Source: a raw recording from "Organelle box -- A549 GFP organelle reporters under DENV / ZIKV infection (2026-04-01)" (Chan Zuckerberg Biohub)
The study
Live human A549 lung adenocarcinoma cells, each well carrying one GFP-tagged organelle marker, were imaged in 3D every 6 hours on a spinning-disk confocal. For this marker, fields were filmed with Dengue virus (18), with Zika virus (17) and uninfected (18), in two wells per condition.

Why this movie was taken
It is one field of many in a survey of organelles under infection, not chosen for what it shows, and may be uneventful. It comes from Zika well A6. Left: GFP-SEC61B, marking the endoplasmic reticulum, as a maximum projection that may not span the full cell depth (gamma 0.7, fixed contrast; the brightest parts can saturate). Right: label-free phase, one plane, reconstructed from brightfield. There are only 4 frames, at 0, 6, 12 and 18 h after the first; filming began a few hours after virus was added, exact delay and dose not given. Scale 0.352 µm per pixel, each panel about 210 µm wide. No channel reports which cells are infected. Cells can move, divide or detach unseen between frames. Bleaching, drift and focus are uncorrected. Fields of one well may overlap and are not independent replicates.

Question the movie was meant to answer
Do the distribution and brightness of the ER marker, and the cells' shape and number, change over 18 h in a Zika-exposed well, and does any change differ from uninfected or Dengue fields?

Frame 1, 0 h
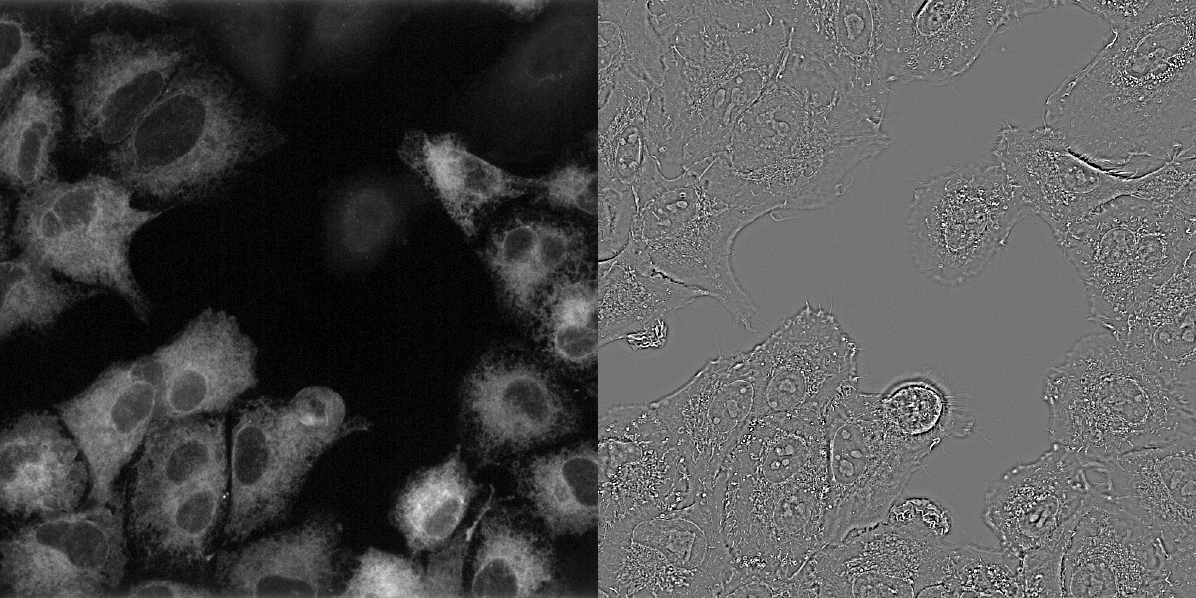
These A549 lung epithelial cells carry GFP on SEC61B, a tail-anchored subunit of the Sec61 channel through which new secretory and membrane proteins enter the ER. The marker therefore traces ER membrane, including the nuclear envelope, which is continuous with it. Zika's RNA genome is translated at this membrane, and in other studies its proteins bend the ER into replication pockets, often gathered beside the nucleus. The experiment asks whether such remodelling, or later cell death, becomes visible over 18 h.

At the start most cells look structurally intact: they lie flat and spread in patches around open substrate, and their ER forms a fine mesh, rimming dark nuclei and thinning toward ruffled or tapering margins. A few cells have much brighter ER, some concentrated beside the nucleus. That could reflect thicker cytoplasm, higher expression or early viral remodelling, and one frame cannot separate these. The cell alone in the gap and the large one near the upper right are clear in phase but faint and blurred in SEC61B, so low expression or a missed focal depth is likelier than ER loss. One rounded cell, its ER wrapped in curved layers at a neighbour's edge, may be dividing or detaching. Infection status is unknown for every cell.

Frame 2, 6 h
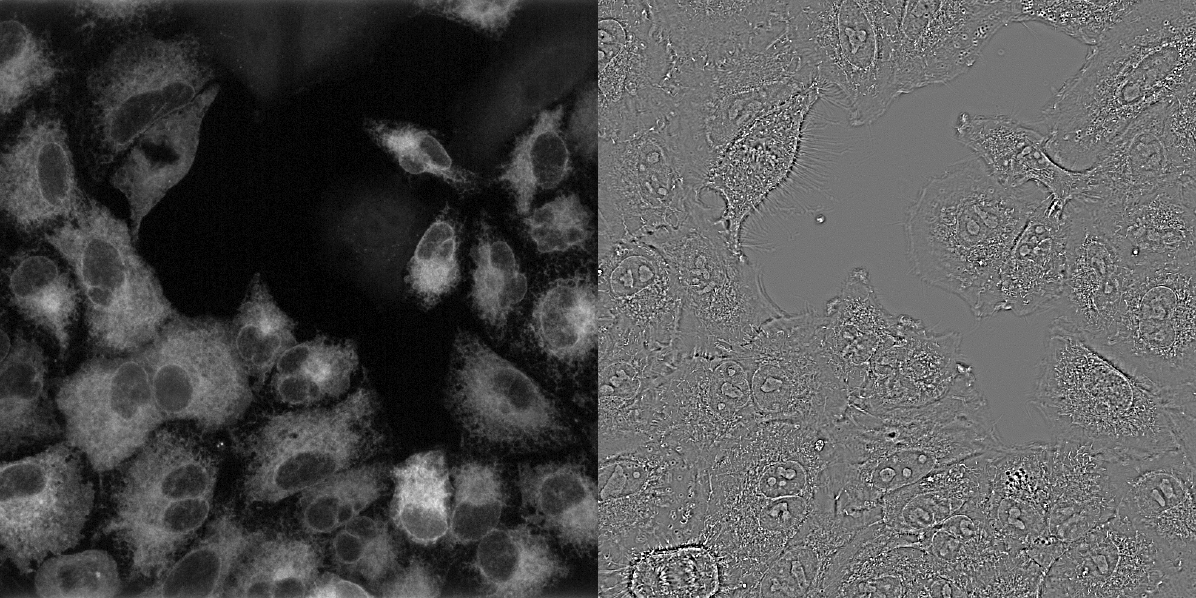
The cells are migrating and dividing, with no obvious wave of death. At the lower left edge a thickened cell has lost its nuclear rim and holds two parallel plates in phase, the clearest sign of mitosis here, at anaphase. The rounded cell at the lower group's edge is gone, and two small, flat cells now sit nearby, probably its daughters, which favours division over detachment. At the upper left, a formerly broad cell has drawn in, leaving many thin retraction fibres on the substrate. It has thickened in phase, and SEC61B is excluded from an irregular central zone without a clear nuclear rim. Entry into mitosis would explain this, though contraction under stress could too.

Several cells, including the two small ones, now concentrate SEC61B beside an indented nucleus. Zika replication compartments can look like this, but uninfected fields of this survey show the same broad concentration, so ER gathered around the centrosome in compact or recently divided cells explains it as well. Other neighbours keep an even mesh.

The faint cell in the gap has spread but stays dim beside a sharp, bright neighbour, making low expression likelier than missed focus.

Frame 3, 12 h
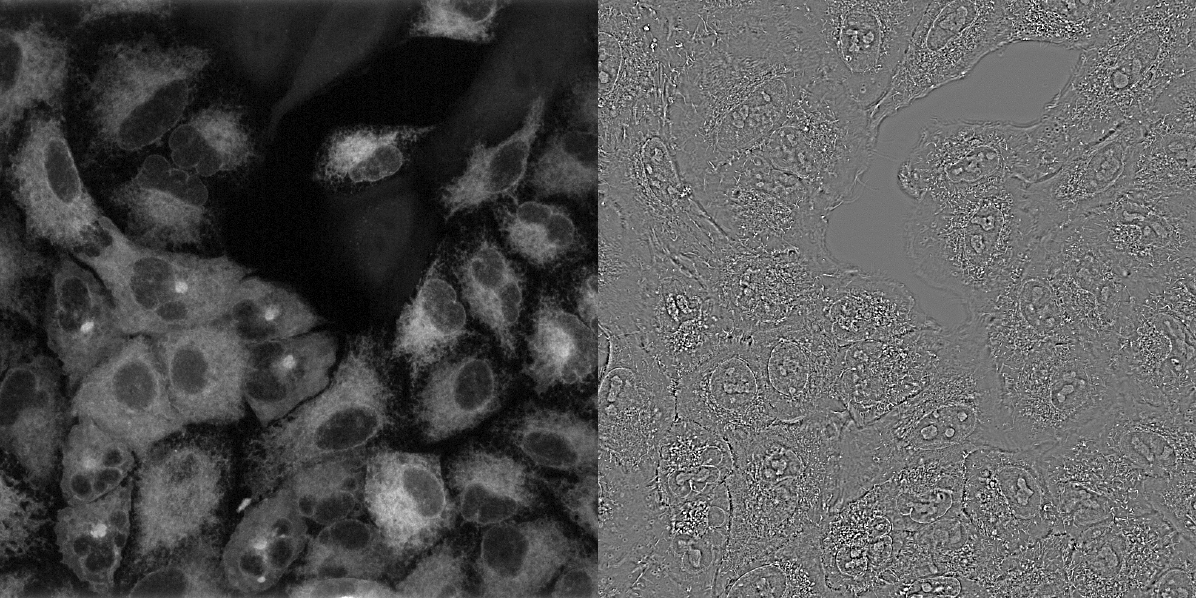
A subset of cells has reorganised its ER, the strongest hint of infection so far. Seven cells in the left and lower groups now hold a compact SEC61B focus about 4 µm wide beside the nucleus, while much of their remaining marker has become a smooth haze reaching the cell edge. The upper ones have largely lost the bright nuclear rim, but the lower ones still outline several dark compartments, either nuclear lobes or vacuoles. The two small cells that concentrated ER beside indented nuclei at 6 h are among them, so centrosomal gathering alone now looks less likely. In HeLa cells, Zika gathers ER clusters into one compartment beside the nucleus where viral RNA is made (PMC10754076). Another Zika field from this well and a Dengue field show such foci at this time, while two uninfected fields show only rare bright spots within ordinary mesh. The haze could be densely packed or vesiculated ER, or GFP freed from membrane; this resolution cannot separate them. Haze alone is weak evidence: the touching pair that is smooth without a focus was already fairly smooth, and some uninfected cells look the same.

Many neighbours keep a normal mesh, so the change is cell by cell, and the altered cells remain attached and spread in phase. The retracted upper-left cell has given way to two cells with lobed nuclei, supporting mitosis over stress. The anaphase cell has gone, and two focus-bearing cells lie just beyond its place, possibly its daughters. Spreading cells have narrowed the gap.

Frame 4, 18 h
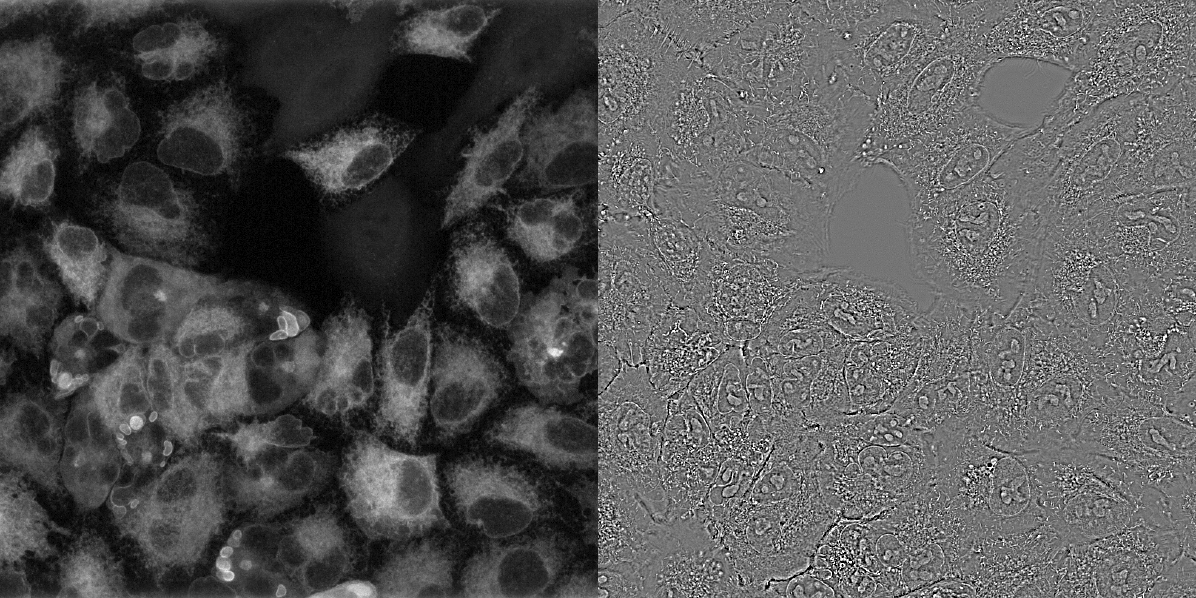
The altered cells have moved to a new stage: SEC61B now outlines clusters of bright-rimmed bodies about 2 to 9 µm across at the margins of the hazy left and lower groups, in or over cells that carried compact foci at 12 h. Their interiors are also brighter than the nearby cytoplasm, so they hold or are wrapped in dense ER. They could be swollen or folded ER, surface blebs, or fragments of dying cells. Zika can cause extensive ER-derived vacuolation ending in death (reviewed in PMC6971992), but the marker alone cannot identify it here.

Four foci that can be matched have kept roughly a third to two-thirds of their excess signal, so the older foci are shrinking or dispersing rather than growing. A spread cell at the right has condensed its broad juxtanuclear ER of 12 h into a bright focus among dark, rounded compartments, at least one of them nuclear, suggesting that more cells are affected. In the place of the hazy touching pair lie four nuclei with indistinct cell borders; division of both cells, migration, overlap in projection or fusion could explain this.

Neighbours keep their mesh and nuclear rims, and spreading cells have split the gap into two small openings, so there is no widespread detachment. Similar bodies occur at 18 h in Zika fields from both wells, but not in two uninfected fields, where only mesh, ordinary bright spots and debris appear. This supports infection as the cause, though no cell's infection is confirmed.

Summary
SEC61B sits in the ER membrane, where secretory and membrane proteins are made and where Zika, in other studies, builds its replication sites. At 0 h most A549 cells hold a fine ER mesh with clear nuclear rims. By 6 h the culture is still dividing: one cell is in apparent anaphase, a rounded cell has apparently given rise to two small ones, and an upper-left cell has retracted with its ER excluded from the centre. Two cells in its place at 12 h suggest that it divided.

At 12 h seven cells in the left and lower groups hold one compact SEC61B focus, about 4 µm wide, beside the nucleus, and much of their remaining ER is a smooth haze. By 18 h clusters of bright-rimmed bodies, about 2 to 9 µm across, lie in or over these groups, the older foci have weakened, and a right-hand cell has condensed a bright focus among dark compartments. Many neighbours keep normal ER, and spreading cells nearly close the gap. Local, late-stage infection would explain this, but no cell is confirmed infected.

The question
ER distribution changes strongly in a subset: mesh at 0 h, foci and haze at 12 h, bright-rimmed bodies at 18 h. Mean SEC61B signal over the field rises by about a third, but the signal per covered area stays nearly level, so crowding explains the rise; brightness changes within cells are local, in foci and rims. By eye the cells increase from nearly thirty to more than forty, and open substrate shrinks from nearly a fifth of the view to about 2%, through likely division and migration, without widespread rounding or detachment. Losses between frames could be missed.

Two uninfected fields, one per well, also crowd and gain total signal, and they contain lobed nuclei, smooth bright cells and occasional bright spots, but not this sequence of compact foci in hazy cells followed by bright-rimmed bodies. Two other Zika fields, one from each well, show foci and bodies. One Dengue field also gains foci and haze, in more cells and with brighter foci, so the response is not specific to Zika. These few fields are suggestive; infection is unmarked, and how often it occurs across the wells was not measured.

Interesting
1. Foci may form by condensation and later disperse. The two small cells and the right-hand cell show a broad juxtanuclear concentration one frame before a compact focus, and four older foci lose signal as bodies appear. Membrane might move from focus to body, or the cells may be deteriorating. Confidence is moderate for the order, low for any transfer; imaging every 30 minutes, then staining for dsRNA and NS3, would test it.

2. The altered cells are mostly contiguous, and by 18 h several nuclei share a hazy area with indistinct borders. Local viral spread, shared ancestry or cell fusion could explain this. Clustering is moderately certain, but fusion is doubtful, since division could supply the extra nuclei; a plasma-membrane dye, mixed differently labelled cells and lineage tracking would separate them.

3. Lobed nuclei are common in uninfected fields too, so they are probably ordinary A549 variability and not a sign of infection. The dark compartments in altered cells are less clear: some contain nucleoli in phase and are nuclear, while others could be vacuoles. Confidence in an infection link is low; DNA and lamin labels, scored blind, would test it.

